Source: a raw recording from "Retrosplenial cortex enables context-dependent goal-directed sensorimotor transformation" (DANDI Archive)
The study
Thirsty head-fixed mice learn to lick for water within 1 s of a 3 ms deflection of one whisker, but only while one of two background noises plays (alternating every 20 trials); licking after a tone is always rewarded. The authors ask how context changes the flow of cortical activity from sensation to movement.

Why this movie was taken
It is one of many widefield recordings of left dorsal cortex through the cleared skull, not chosen for its content. The marker is jRGECO1a (brighter means more neuronal population calcium; mouse line inferred); single cells are not resolved. One dF/F panel, -4.8% (black) to +6.8% (white), with each pixel's 25th percentile subtracted. Anterior is right, lateral up, midline along the bottom; the top right corner is outside the brain and can flicker with movement. Pixels 27.8 µm. 200 frames, 0-29.85 s, each averaging 15 raw frames (about 0.15 s). Pink noise (whisker not rewarded): whisker deflection 2.9 s (first lick about 3.3 s, no water); no-stimulus trials 9.8 and 17.8 s (no lick response); whisker deflection 28.3 s (no lick response). Other movements are not listed. No haemodynamic, motion or bleaching correction, so blood volume and movement also alter brightness.

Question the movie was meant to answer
Does cortical brightness change around whisker deflections, licking or no-stimulus trials in this context, and if so where and when?

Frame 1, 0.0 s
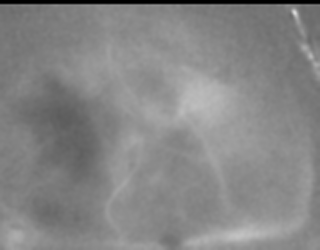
The neurons here form the left dorsal cortex of an awake, thirsty mouse, running from visual areas at the back, through whisker and limb somatosensory cortex laterally, to motor and premotor areas in front. When a population fires, calcium entry brightens jRGECO1a, so each region reports pooled spiking and synaptic activity rather than single cells. In mice generally, a whisker flick reaches barrel cortex (wS1) via brainstem and thalamus within tens of milliseconds, then secondary somatosensory (wS2) and whisker motor cortex; licking engages frontal motor areas and broader cortex. Pink noise marks the unrewarded context, so the test is whether the 2.9 s deflection still drives this chain, and how the lick that follows differs from trials without licking.

Now, before any stimulus, the cortex is already unevenly active. A central-lateral patch, probably tongue/jaw somatosensory cortex (tjS1) from its atlas position, sits 3-4% above its own low baseline, while a posterior patch, probably visual and adjoining parietal cortex, lies near or slightly below it. This could reflect spontaneous activity or an unlisted orofacial or other movement. Branching vessels and the bright anterior midline stand out too, so blood volume or brain motion probably contributes; one frame cannot separate these.

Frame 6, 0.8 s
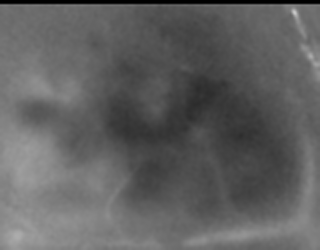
The cortex is fluctuating spontaneously, region by region, with no task stimulus yet delivered. Activity in the probable tongue/jaw somatosensory cortex (tjS1) first spreads to a second somatosensory focus just behind it. Meanwhile the posterior, probably visual-parietal, population drops sharply, reaching its low at about 0.3 s. A compact part of somatosensory cortex, between tjS1 and wS1, then flares at 0.5 s and is gone one frame later. By 0.8 s the pattern has nearly reversed: tjS1 and frontal cortex have sunk below their own baselines, while posteromedial cortex has recovered above the regions in front of it.

Such quick, local swings suit synchronous firing and pauses in firing better than blood volume, which usually changes over a second or more; the midline and vessel outlines stay comparatively steady. The broad frontal fall is probably a shared lull in excitatory drive, perhaps with a change in arousal or an unlisted movement. Any response at 2.9 s must therefore be judged against a baseline that itself moves by several percent.

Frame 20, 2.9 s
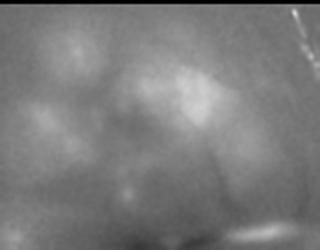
The sensorimotor cortex has fallen into a deep, shared lull and rebounded. The dip deepens within one frame at 1.2 s, going below the display range across the probable tongue/jaw somatosensory cortex (tjS1) and its neighbours until about 1.8 s, while posterior, probably visual-parietal, cortex stays active. Medial and frontal populations recover first, by about 2.2 s; tjS1 returns near baseline by 2.4 s, with the somatosensory cortex just behind it lagging, and is now the most active region at about 4%. The fast onset and opposite regional signs suit a pause in synchronous firing, perhaps in quiet wakefulness, though extra blood after the early somatosensory activity could deepen the dip.

The whisker deflection falls at about this frame, but the strong activity lies in tongue/jaw rather than whisker cortex and was already climbing at 2.7 s, so the stimulus did not start it; wS1 itself is only about 1% above baseline. A separate posterolateral focus, probably auditory cortex, was present by 2.4 s while the background noise played. The first lick is still about 0.4 s away; lick preparation or unlisted orofacial movement remains possible. The midline, steady earlier, now brightens in front and darkens behind, suggesting vascular change or brain motion.

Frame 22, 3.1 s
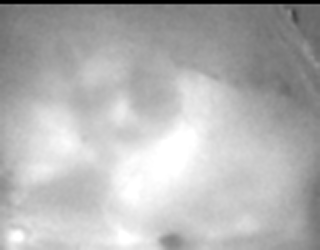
The whisker deflection is now probably reaching the cortex, and a much larger wave of activity follows within one frame. By 3.0 s, a compact population well behind the tongue/jaw patch lights up where little stood out before. It lies at the wS1 position and rises by nearly 5% within one frame. At 3.1 s a weaker focus stands out laterally at the wS2 position. In wide-field imaging of other mice, single-whisker deflection likewise evokes focal wS1 and wS2 responses (PMC8285666). The tongue/jaw activity, already rising before the stimulus, simply strengthens.

Also at 3.1 s, an elongated medial sensorimotor band, probably including trunk and limb cortex, exceeds the display range, while frontal motor and posterior, probably visual-parietal, populations rise strongly. The somatosensory cortex between wS1 and the tongue/jaw area lags behind.

This broad recruitment falls just before the first lick, so it may combine whisker-evoked spread, lick preparation and the start of body movement or arousal. Change outside the brain supports movement, which may also add artefact. In a calcium-insensitive control from another mouse, the onset of licking brightened the posterior midline by up to 9% within 0.3 s, but the medial sensorimotor cortex far less, so the midline rise here is less trustworthy than the medial band.

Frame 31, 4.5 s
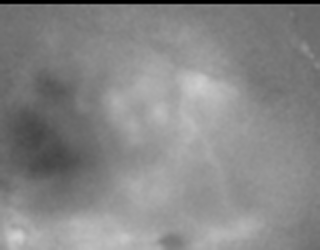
The cortex passes from a brief, broad surge into a longer active state around licking, then leaves it abruptly in the posterior regions. The medial sensorimotor band shrinks to a compact core by 3.3 s, as licking begins, and fades further by 3.6 s. The wS1 candidate has also lost prominence, as expected after a 3 ms deflection. Frontal and posterior, probably visual-parietal, populations stay elevated, while the probable tongue/jaw somatosensory cortex and the medial core strengthen again between 3.9 and 4.2 s. This sustained phase outlasts a simple sensory response, and strong tongue/jaw activity fits licking, with other movement and arousal probably contributing.

Between 4.2 and 4.5 s, posterior cortex plunges below baseline as the medial core fades; weaker tongue/jaw activity remains. Movement-related change outside the brain subsides over about the same time, so the drop may mark movement ending and a synchronous lull. Increased blood volume could add to the decline, but is unlikely to explain such an abrupt regional fall alone.

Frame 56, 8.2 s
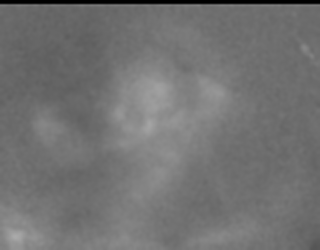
With no task stimulus, the posterior, probably visual-parietal, cortex goes through another, deeper lull and rebound, while sensorimotor cortex stays active. The posterior population largely recovers from the 4.5 s drop by 5.1 s, and tongue/jaw somatosensory activity strengthens, then joins activity in the somatosensory cortex behind it by 5.7 s. Posteromedial cortex drops first, at 6.0 s; by 6.3 s a broad posterior territory reaching the midline falls close to the display floor, yet neighbouring somatosensory cortex remains well above baseline across a steep border. Between these frames, at 6.1 s, a compact population near the wS1 position flares to about 5% although no whisker was deflected. Posterior cortex has rebounded by 6.6 s, swinging about 9% within 0.3 s, and by 7.0 s is joined by strong somatosensory foci; most of this fades by 7.7 s, leaving weak patches at 8.2 s.

This sequence suits a regional pause in synchronous firing followed by renewed recruitment, perhaps with fluctuating arousal. Blood volume is unlikely to reverse so far in 0.3 s, though small shifts at vessel edges suggest some brain motion. Since the lull recurs well after the first lick, it weakens my link between the 4.5 s drop and movement ending, although unlisted movements remain possible.

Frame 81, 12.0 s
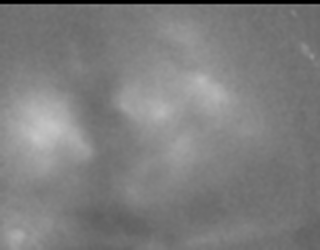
Without a whisker deflection, the cortex produces another large sensorimotor surge, so this pattern does not need whisker input. The tongue/jaw somatosensory population and one behind it strengthen by 8.9 s and stay active at 9.4 s, while posterior, probably visual-parietal, cortex drops into a third sharply bordered lull. Posterior cortex is back above baseline by 9.6 s, just before the no-stimulus trial at 9.8 s, and the tongue/jaw and frontal populations fall quiet in the frame containing the trial. Nothing widespread lights up; by 10.2 s a compact patch remains at the wS1 position, again without a deflection.

Tongue/jaw somatosensory cortex then flares by 10.8 s. By 11.4 s the medial band, probably trunk and limb cortex, dominates as most of the cortex rises, with a lateral focus near wS2; by 12.0 s the band has collapsed, leaving posterior cortex strongest. Change outside the brain and along the midline accompanies the peak, suggesting unlisted body movement, with some artefact possible. The resemblance to 3.1 s favours movement or arousal for that medial surge too, though the whisker could have triggered the movement then.

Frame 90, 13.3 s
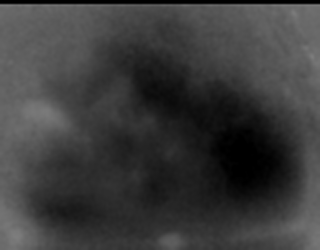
The cortex moves from patchy activity into its broadest lull so far, with no task stimulus. Tongue/jaw somatosensory cortex and the population behind it strengthen at 12.3 s and fade by 12.6 s, while posterior, probably visual-parietal, cortex stays active. A compact somatosensory population in front of wS1 then flares at 12.9 s as frontal cortex already dims, and one frame later a second focus lies about 0.6 mm further forward, in tongue/jaw cortex. Frontal motor and medial sensorimotor cortex sink by 13.2 s with posterior cortex still elevated. One frame later nearly everything is below baseline, frontal motor cortex is at the display floor, and only a posterolateral remnant stands out.

The silence therefore appears first in front and reaches posterior cortex last, unlike the earlier posterior lulls, so these pauses are not tied to one region. A loss of shared excitatory drive, perhaps in quiet wakefulness after the suspected movement, would fit. Extra blood following the 11.4 s surge, about two seconds earlier, could deepen the dip by absorbing light, but the final one-frame plunge is probably too fast for blood alone.

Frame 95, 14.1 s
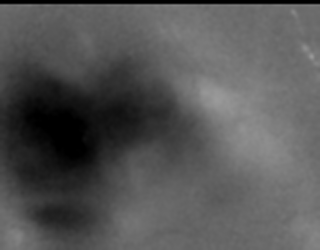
The lull leaves the front of the cortex and settles in the back, again with no task stimulus. Frontal motor cortex climbs off the display floor by 13.5 s and is near baseline by 13.7 s, too fast for blood clearance, so extra blood probably contributed little to its 13.3 s plunge. The central-lateral, probably somatosensory, population stays suppressed longer, and its quiet patch shrinks as medial sensorimotor cortex recovers.

Posterior, probably visual-parietal, cortex drops at 13.7 s, partly recovers one frame later, then falls again to the display floor by 14.1 s. Such stop-start silencing suits alternating synchronous pauses and firing, perhaps a slow rhythm of quiet wakefulness, though 0.15 s frames barely resolve it. A small lateral focus, possibly auditory or temporal association cortex, flares at 13.7 s and fades.

By 14.1 s the silence reaches forward into somatosensory cortex, while a frontolateral band rises modestly above baseline. The regions thus rejoin activity separately rather than through one shared recovery.

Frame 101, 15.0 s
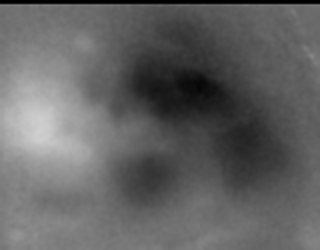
The lull moves from the back of the cortex to the front, again with no task stimulus. Posterior, probably visual-parietal, cortex climbs to near baseline at 14.3 s, falls again at 14.4 s, then rises above baseline at 14.6 s and stays active; the posteromedial, possibly retrosplenial or medial visual, population swings with it. With the swings since 13.7 s, this supports alternating synchronous pauses and firing. In awake mice, visual cortex shows spontaneous bouts near 5 Hz, accompanied by similar ones in retrosplenial cortex (PMC12894671). Successive pauses here are about 0.15-0.3 s apart, the shortest spacing these frames can show, so the true rhythm could be faster.

Somatosensory cortex stays suppressed through these reversals, its quiet core shrinking by 14.8 s. Activity along the front of tongue/jaw and frontal cortex fades after 14.3 s, and a small tongue/jaw focus active at 14.8 s is lost one frame later, when silence covers somatosensory and frontolateral cortex plus a separate medial sensorimotor patch. The midline and tissue outside the brain change little, so large movement is an unlikely cause; neighbouring populations probably pause semi-independently.

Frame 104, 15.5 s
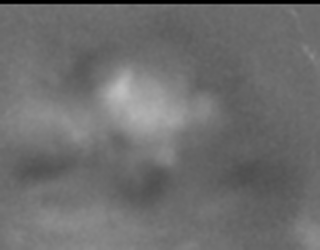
The frontal lull deepens, then somatosensory cortex breaks it by firing again, with no task stimulus. At 15.2 s silence joins somatosensory, frontal motor and medial sensorimotor cortex into one territory, partly at the display floor, while posterior, probably visual-parietal, cortex stays strongly active. A weak focus at the rear edge of this silence marks where a compact somatosensory population flares to nearly 5% at 15.3 s as the surrounding cortex begins to recover. By 15.5 s activity has spread both ways from that flare: its brightest point now lies further back and laterally, near wS1, while weaker activity extends forward into the previously silent cortex. Frontal cortex is near baseline, and posterior activity has largely faded.

This suits a local switch from a synchronous pause to firing that then recruits neighbours, perhaps through horizontal connections or shared thalamic drive. The steady tissue outside the brain argues against large movement, though whisking remains possible. The flare sits about 0.4 mm in front of the 3.0 s wS1 candidate, so it may be a neighbouring part of somatosensory cortex and says little against that attribution.

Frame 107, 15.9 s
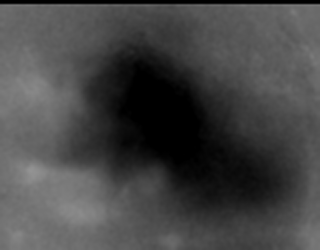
The somatosensory cortex fires only briefly before falling silent again, as activity passes forward and the pause spreads behind it. By 15.6 s the population that had just flared is below baseline, while tongue/jaw somatosensory and adjoining frontolateral motor cortex light up along its front edge, about 1 mm ahead of the 15.3 s flare, with a separate focus in posterior, probably visual-parietal, cortex. That band largely fades by 15.8 s, and silence extends into medial sensorimotor and frontal motor cortex. At 15.9 s the somatosensory core reaches the display floor, while posteromedial cortex stays modestly active across a sharp border.

The sequence since 15.3 s suits a travelling burst, moving forward at roughly 3 mm/s, followed by synchronous silence, probably from synaptic inhibition, reduced thalamic drive or both. The initial reversal is too fast for blood volume, though that could add to the depth. Tissue outside the brain changes little, arguing against large movement. The lull was thus interrupted for only about 0.3 s.

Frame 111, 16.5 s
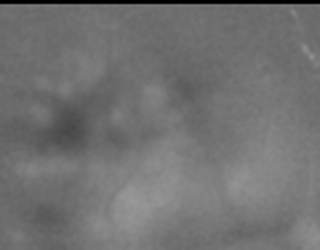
The cortex leaves its deep frontal and somatosensory silence and settles into weak, nearly even activity, with no task stimulus. Most of the silent territory climbs off the display floor within one frame, by 16.1 s, so the blood contribution I allowed for at 15.9 s was probably small. Recovery is uneven: a lateral somatosensory core stays suppressed through 16.2 s, while a compact population at its rear edge, at the wS1 position, fires without any whisker deflection, and posterior, probably visual-parietal, cortex brightens to a peak.

By 16.4 s posterior activity has dropped, leaving quiet patches, as medial sensorimotor cortex and a smaller frontal motor focus rise modestly. At 16.5 s most regions lie near or slightly above baseline, with only shallow posterior dips.

Firing thus returns patchily, and the large contrasts between regions fade. This would fit less synchronous firing, perhaps with rising arousal or whisking. Tissue outside the brain brightens slightly from 16.1 s, so a small movement is possible, but no sensorimotor surge like that at 11.4 s accompanies it.

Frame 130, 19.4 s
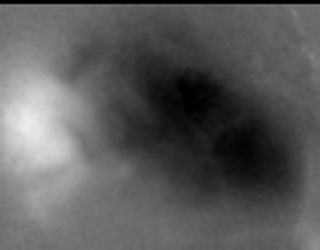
The posterior cortex pauses as the no-stimulus trial passes, then swings in and out of silence while sensorimotor cortex slides into its own lull. At 17.0 s compact somatosensory populations and a posterolateral one, probably auditory cortex, fire over a modest frontal rise. Posterior, probably visual, cortex is below baseline by 17.7 s, before the 17.8 s trial, and forms a sharply bordered lull at 17.9 s; by 18.0 s it has partly recovered and activity has faded to a weak somatosensory patch. No broad surge like that at 3.1 s appears.

At 18.5 s posterior cortex is near the display floor beside active somatosensory cortex. By 18.9 s it has rebounded while frontal and medial cortex sink around one bright somatosensory focus, but it falls to the floor again at 19.1 s and returns strongly one frame later. By 19.4 s the somatosensory focus is silent too, and posterior cortex is strongly active.

Alternating synchronous pauses and firing fit, probably as arousal falls; posterior reversals of about 8% in one frame are too fast for blood alone. The posterior pause began before the trial, so the trial need not have caused it. Little change outside the brain argues against large movement.

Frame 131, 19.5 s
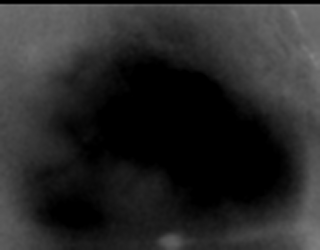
Nearly the whole visible cortex now falls silent together, 1.7 s after the no-stimulus trial. The pause that already held somatosensory and frontal motor cortex deepens to the display floor and joins across central-lateral and medial sensorimotor territory. Posterior, probably visual-parietal, cortex drops from strongly active to below baseline in one frame, and a separate posteromedial, possibly retrosplenial or medial visual, population reaches the floor. No active region remains, so this lull is more complete than the one at 13.3 s, which left a posterolateral remnant. Both reached posterior cortex last.

A fall of roughly 8% within 0.15 s suits synchronous loss of firing and is too fast for blood volume alone. A midline spot, probably vascular, and tissue outside the brain stay near baseline, arguing against a change in illumination or large movement. Regions that had been alternating now pause together, probably through a shared withdrawal of thalamic or arousal-related drive, although spread between cortical areas could also recruit them.

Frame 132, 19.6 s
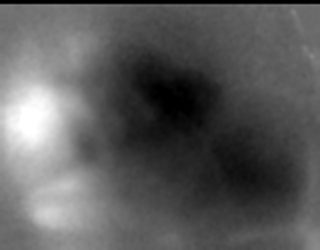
The posterior cortex fires again while sensorimotor cortex remains in its pause, so the cortex-wide silence lasts only about one frame. A posterior population, probably visual cortex, goes from below baseline to beyond the top of the display range. The separate posteromedial population, possibly retrosplenial or medial visual, swings from the display floor to several percent above baseline. Central-lateral somatosensory and frontal motor cortex only begin to recover: their shared silent territory shrinks to two cores, with the somatosensory one still near the floor.

Posterior cortex was active at 19.4 s, silent at 19.5 s and active now, repeating the roughly 0.3 s alternation seen around 14 s. Blood volume cannot reverse this fast, and tissue outside the brain changes little, arguing against large movement. The 19.5 s silence was therefore probably a brief posterior pause overlapping a longer sensorimotor one, which weakens my suggestion of one shared withdrawal of drive. Rebound firing in thalamocortical circuits could underlie the posterior return, but these frames cannot show it.

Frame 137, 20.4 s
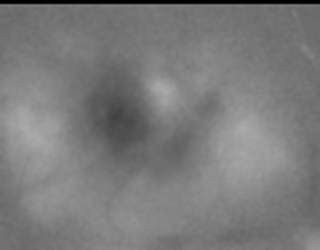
The cortex ends its deep pauses and drifts back toward even activity, but first almost all of it falls silent once more. Posterior, probably visual, cortex fires most strongly at 19.8 s, weakens at 20.0 s, and by 20.1 s is near the display floor together with the posteromedial population. Because somatosensory and frontal cortex have not yet recovered, practically the whole visible cortex is again below baseline, as at 19.5 s though less deeply. Both posterior populations are above baseline at 20.3 s. The two posterior silences are thus about 0.6 s apart, so the 0.3 s alternation I described at 19.6 s is irregular, or sampled too coarsely to time.

Sensorimotor cortex recovers separately. A medial, possibly trunk or parietal, population rises from 19.8 s while its neighbours stay silent. A somatosensory focus emerges at the rear of the silent core, near wS1, by 20.1 s and lies about half a millimetre further forward at 20.3 and 20.4 s as the core in front of it fades. This suits firing that spreads or is recruited in sequence into paused cortex. By 20.4 s frontal motor cortex is modestly active, and a quiet patch remains behind the focus. Little changes outside the brain, arguing against large movement.

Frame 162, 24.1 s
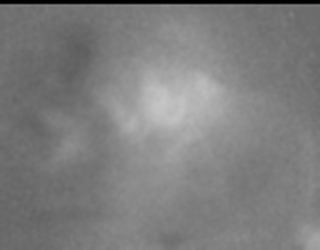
The cortex breaks out of its alternating pauses through another broad surge, then holds somatosensory activity while posterior cortex still pauses at times. Posterior, probably visual, cortex exceeds the display range at 20.7 s, and at 21.0 s posterior and tongue/jaw somatosensory populations fire strongly on either side of a still-silent somatosensory core. At 21.5 s a central sensorimotor population, probably limb cortex, exceeds the display range; its activity moves laterally into the recovering core by 21.8 s while frontal motor cortex rises. Unlike the medial bands at 3.1 and 11.4 s, this surge is centred about a third of a millimetre or more further laterally, so it is a related but different recruitment. Tissue outside the brain changes slightly just before it, so unlisted movement or arousal is possible.

The peak fades by 22.2 s, but somatosensory cortex, chiefly tongue/jaw, stays mostly elevated to 24.1 s, its active foci shifting and weakening, which suits continued firing, perhaps with orofacial movement, better than slow calcium decay. Posteromedial cortex dips at 22.9 s and a posterior patch falls about 3% below baseline at 23.4 s; a pause or increased blood volume after the surge could explain them. Only shallow posterior contrasts remain by 24.1 s.

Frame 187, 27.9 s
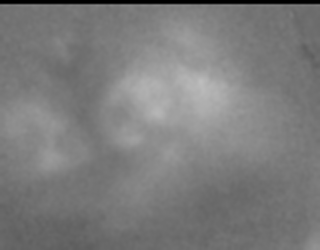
The somatosensory cortex fires in brief, local bursts before settling into moderate activity, still with no task stimulus. At 24.8 s tongue/jaw somatosensory cortex flares to nearly 6% together with a posterior, probably visual, focus, leaving a small quiet patch behind it; both have weakened by 25.4 s. A compact population close to wS1 flares at 25.5 s, and a different somatosensory population further forward at 26.1 s. Posterior cortex is broadly active at that moment, but medial sensorimotor cortex is suppressed around two small active foci. By 26.7 s the population that flared at 26.1 s is below baseline, suggesting a burst followed by a pause, though blood volume could deepen the dip over this interval.

These contrasts are milder than the deep pauses near 19.5 s and suit partly independent local firing. Small changes outside the brain leave minor movement possible, but no broad surge appears.

By 27.9 s somatosensory cortex is again modestly elevated, as before the 2.9 s deflection, so the 28.3 s stimulus will also meet already active cortex.

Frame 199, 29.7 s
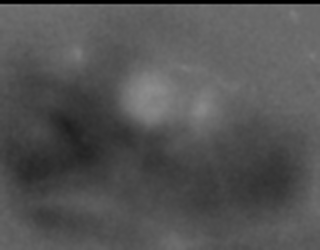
The second whisker deflection is followed by a broad surge, this time without a lick response, but its wS1 response is hard to separate from activity already under way. Somatosensory firing is shifting backward when, in the 28.2 s frame, a compact population near wS1 flares together with posterior, probably visual, cortex. The 28.3 s deflection leaves at most the end of that frame, so the flare probably began spontaneously. By 28.5 s activity is strong at the wS1 position of the 3.0 s candidate and beside it near wS2, consistent with a sensory contribution.

In that same frame the medial sensorimotor band dominates a widespread rise, as at 3.1 s, so that surge does not require licking. Changes outside the brain and at the midline again suggest body movement, possibly whisker-triggered. By 28.8 s the band and frontal activity have weakened and posterior cortex is back at baseline, not sustained as after 3.3 s, consistent with licking supporting that longer phase.

Posterior cortex plunges into a deep lull at 28.9 s, about 0.6 s after the deflection, while somatosensory cortex stays active. It recovers to near baseline at 29.1 s, when tongue/jaw foci strengthen, and falls again by 29.4 s; by 29.7 s the silence includes medial and frontal cortex, sparing two weak somatosensory foci. Synchronous pausing fits; increased blood volume after the surge may add.

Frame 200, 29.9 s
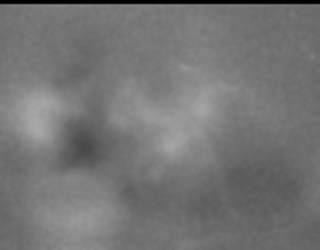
The posterior cortex resumes firing in separate patches, while frontal motor cortex recovers more slowly. Within one frame a posterior, probably visual, population swings from below baseline to match the most active somatosensory foci, and the posteromedial, possibly retrosplenial or medial visual, population rises modestly. Between them and somatosensory cortex, a compact, possibly parietal or medial visual, population stays suppressed. A shared restoration of drive would not by itself explain so patchy a return; local inhibition or uneven thalamic input could.

The larger somatosensory focus that survived the lull breaks up, and a neighbouring medial population brightens, suggesting that firing shifts or spreads toward medial sensorimotor cortex. The posterior reversal is too fast for blood clearance, so blood probably contributed less to that lull than I allowed at 29.7 s, though it may help hold frontal cortex slightly low. With little change outside the brain, and 1.5 s after the deflection, this looks like the spontaneous pause-and-rebound seen without stimuli rather than a late sensory response.

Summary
The dorsal cortex of this awake mouse never rests at one level. Sensory, motor and posterior populations, linked by thalamic and cortical connections, switch between firing and shared pauses, reported as pooled jRGECO1a calcium.

After a sensorimotor lull at 1.2-1.8 s, tongue/jaw somatosensory cortex was already rising when the whisker was deflected. A compact population at the wS1 position then lit up at 3.0 s. A broad surge led by the medial sensorimotor band came at 3.1 s, and frontal, tongue/jaw and posterior activity outlasted the first lick until about 4.2 s. A very similar surge at 11.4 s, and a more lateral one at 21.5-21.8 s, had no whisker deflection; another medial surge followed the second deflection, at 28.5 s, without a lick response.

Between surges, posterior, probably visual-parietal, cortex paused and rebounded repeatedly (6.3, 9.4, 14.1, 18.5, 19.1, 28.9 s), largely independently of somatosensory cortex. The pauses were deepest from 13.3 to 16 s and from 18.5 to 20.1 s; nearly all visible cortex was below baseline for single frames at 13.3, 19.5 and 20.1 s. Contrasts were generally milder from about 22 s until posterior cortex fell silent again at 28.9 s. Many reversals were too fast for blood volume alone.

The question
The movie answers partly. After the first deflection the wS1 position brightened by nearly 5% in one frame (3.0 s), its largest one-frame rise in the clip, then medial sensorimotor, frontal and posterior cortex followed (3.1 s). After the second, wS1 and the medial band were bright at 28.5 s, but somatosensory firing near wS1 had flared at 28.2 s, probably before the stimulus could act. Weaker bursts near wS1 (6.1, 10.2, 16.2, 25.5 s) and surges (11.4, 21.5 s) occurred without deflection, so the first wS1 response is probable, the second uncertain, and neither surge is securely sensory. In another session of this mouse, one unrewarded deflection without a lick response brought no wS1 rise. Frontal and posterior activity lasted longer with licking (3.3-4.2 s) than without (28.8 s), but this is one trial each. No-stimulus trials at 9.8 and 17.8 s brought no immediate broad surge. Movement and blood are uncorrected: a calcium-insensitive control from another mouse brightened strongly along the posterior midline at licking. Without rewarded-context trials here, context cannot be assessed.

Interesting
1. Posterior and posteromedial cortex pause together but independently of somatosensory cortex, whose frame-to-frame changes are uncorrelated with theirs; the lulls occasionally overlap into near-total silence (19.5, 20.1 s). This could mean separate thalamocortical rhythms in quiet wakefulness. I am fairly sure of the independence, unsure of the rhythm, which 0.15 s frames cannot resolve, or its cause. Full-rate, blood-corrected imaging with pupil tracking and thalamic recording would test it.

2. Somatosensory bursts tend to step forward toward tongue/jaw cortex, by 0.5-1 mm within 0.3 s (12.9-13.1, 15.3-15.6, 20.1-20.4 s), although at 15.5 s activity also spread backward. Horizontal spread or sequential thalamic drive could explain it. Confidence is moderate for the pattern, low for the mechanism; flow analysis over many events, then local silencing of the rear focus, would test it.

3. The medial sensorimotor band peaks in surges with or without whisker deflection (3.1, 11.4, 28.5 s), alongside changes outside the brain. It may report body movement or arousal, moderately likely, with artefact possible. Body video aligned to surges and calcium-independent reference imaging would test it.

